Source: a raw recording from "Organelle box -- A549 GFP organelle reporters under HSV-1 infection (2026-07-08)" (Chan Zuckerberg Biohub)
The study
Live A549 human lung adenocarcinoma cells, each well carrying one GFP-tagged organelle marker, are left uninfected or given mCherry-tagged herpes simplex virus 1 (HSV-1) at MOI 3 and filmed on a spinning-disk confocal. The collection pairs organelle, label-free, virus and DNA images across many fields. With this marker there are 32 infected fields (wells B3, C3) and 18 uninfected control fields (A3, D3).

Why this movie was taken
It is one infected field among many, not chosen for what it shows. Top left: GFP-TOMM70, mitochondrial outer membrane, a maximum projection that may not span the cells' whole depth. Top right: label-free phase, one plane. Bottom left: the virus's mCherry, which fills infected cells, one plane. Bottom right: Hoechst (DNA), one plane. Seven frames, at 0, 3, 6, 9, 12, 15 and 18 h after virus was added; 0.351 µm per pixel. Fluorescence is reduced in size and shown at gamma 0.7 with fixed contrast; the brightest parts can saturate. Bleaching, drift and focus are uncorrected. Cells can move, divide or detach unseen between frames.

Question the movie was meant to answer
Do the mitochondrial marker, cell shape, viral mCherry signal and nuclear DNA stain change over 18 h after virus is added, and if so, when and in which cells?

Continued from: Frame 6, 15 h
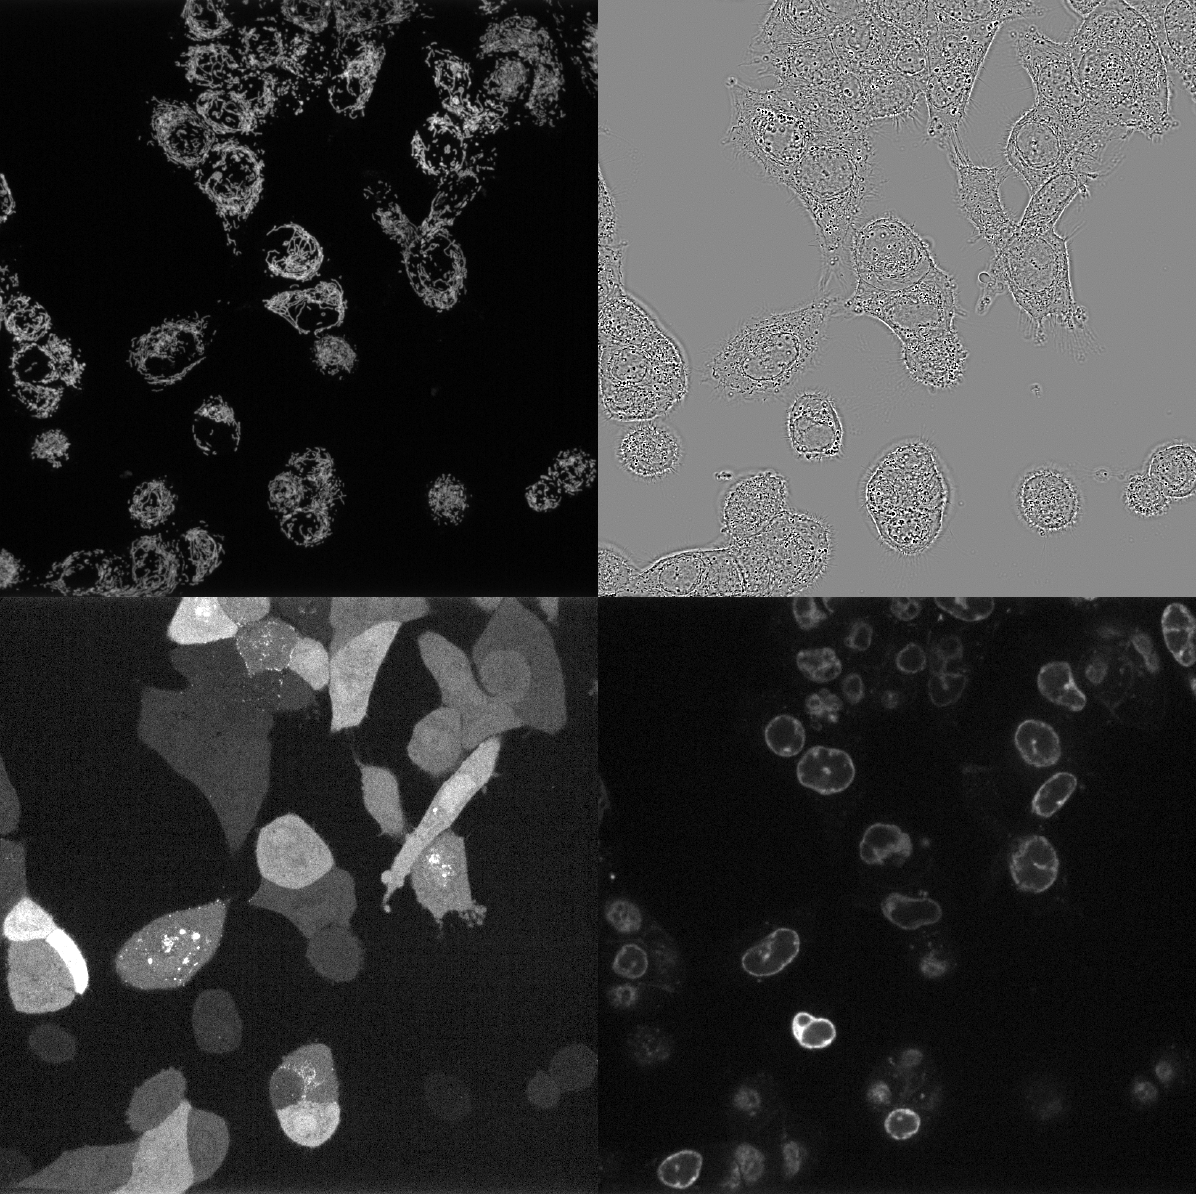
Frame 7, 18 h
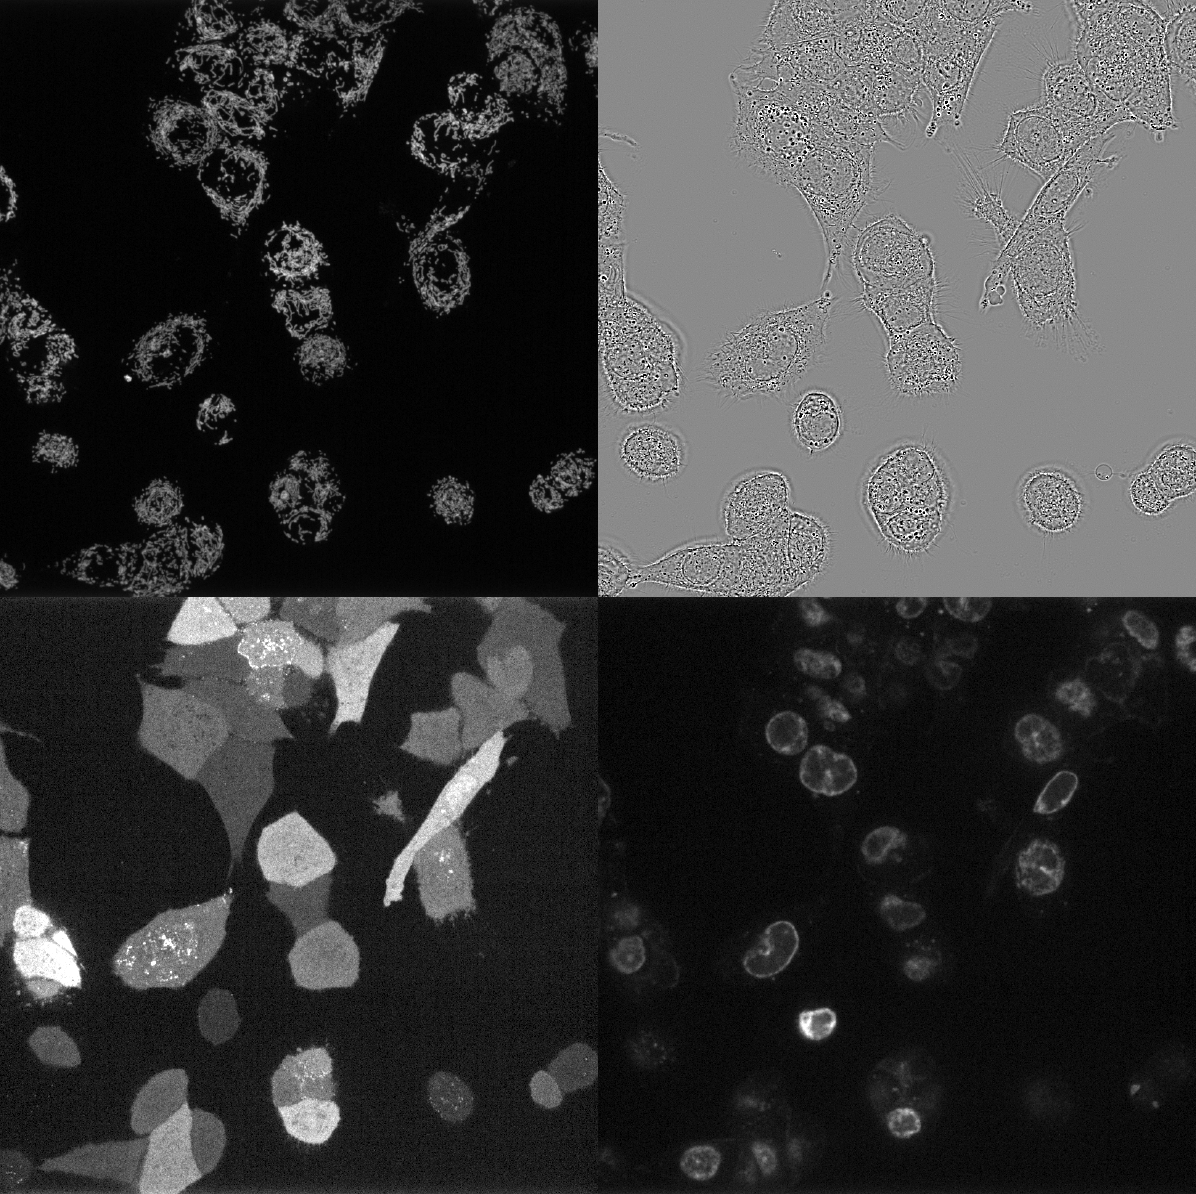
Late starters are catching up as viral product keeps accumulating: the lowest cell of the central trio rises from faint to clear mCherry, and rounded lower cells brighten too. Because one tightly apposed upper-island cell now outshines its neighbours across a sharp border, there is still no sign of fusion.

Mitochondria also change. The trio's top cell trades long threads for short, clustered pieces, probably through fission, and the large infected cell's perinuclear ring now consists mainly of short pieces, so its threads have not been spared. Most cells retain GFP-TOMM70, so remodelling does not mean wholesale mitochondrial loss.

Beside the slender cell, an mCherry-positive body collapses to a small star on retraction fibres, with little TOMM70. It shows no Hoechst-stained nucleus at 15 or 18 h and was continuous with the infected cell above it at 12 h, so it is probably a process or fragment of that cell. The vesicle-packed cell shrinks around a nucleus about a quarter smaller than at 15 h, possibly dying after all.

The formerly tailed cell's puncta become more numerous and slightly smaller, with little change in total area, so they are redistributing or breaking up rather than simply merging, although focus may contribute.

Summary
HSV-1 uses the host nucleus to express and copy its genome, and these A549 cells were remodelled at very different rates. At 0 h they were spread in islands, with textured nuclei, short mitochondrial rods and no detectable mCherry. Mitochondria lengthened by 3 h. At 6 h the first cells made faint mCherry; the slender cell's nucleus had hollowed, and many cells had retracted, including reporter-negative ones. By 9 h about half the cell-covered area was positive, and Hoechst-stained chromatin lined the nuclear rim in the large cell and its neighbours, probably because replication compartments displaced it, as described in other infected cells (PMC6832731). Lower cells had rounded, many with little or no reporter. Infection reached nearly every visible cell by 15 h, and late starters brightened by 18 h. Mitochondria shortened in several rounded cells from 12 h, in the trio's lowest cell by 15 h, and in the trio's top cell and the large infected cell by 18 h. Most cells remained attached and retained TOMM70, so widespread lysis had not occurred.

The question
All four features change. Viral mCherry rises from 6 h in a few cells, through about half the cell area at 9 h, to nearly all cells at 15 h. Rim-weighted chromatin appears at 6 h in the slender cell and other faintly positive areas, is unmistakable at 9 h and is common by 15 h, giving the strongest link to infection; three uninfected fields show no comparable hollowing. Cells here cover 12% less surface by 6 h and 21% less by 18 h, while those uninfected fields gain 19 to 41%, so retraction goes with virus treatment even in reporter-negative cells, though single cells can respread. Mitochondria lengthen at 3 h in three virus-treated fields but not in the uninfected ones, then shorten unevenly at 12 to 18 h. Other work reports elongation at 8 to 12 h in infected mouse fibroblasts (PMC11045090) and fragmentation in a human cell model (PMC8609356). Whether early, reporter-negative changes need viral genes or only the inoculum is unresolved. General Hoechst dimming is not interpretable, since uninfected nuclei dim too and bleaching and focus are uncorrected.

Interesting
1. Rounding is uncoupled from reporter level. The formerly tailed cell rounds at 9 h and respreads by 12 h as mCherry rises, while the bright slender cell stays elongated and faint lower cells stay round. An early viral effect, or a weakly adherent state that slows infection, could explain this. The pattern is fairly certain, the cause is not. Test: film every few minutes with an actin or adhesion marker, adding inactivated virus as a control.

2. Neighbours differ by hours in reporter onset, and sharp borders persist to 18 h. Late cells may be slow primary infections or secondary ones. Asynchrony is certain, its source is not. Test: add neutralising antibody after entry and vary MOI; antibody may miss direct cell-to-cell spread.

3. Many bright mCherry puncta in the large and formerly tailed cells lie within the nuclear outline, and in the tailed cell they become more numerous and slightly smaller by 18 h. Nuclear aggregates, or lysosomes above or below the nucleus, are possible; confidence is low. Test: z-stacks with a nuclear envelope marker, LAMP1 and p62.

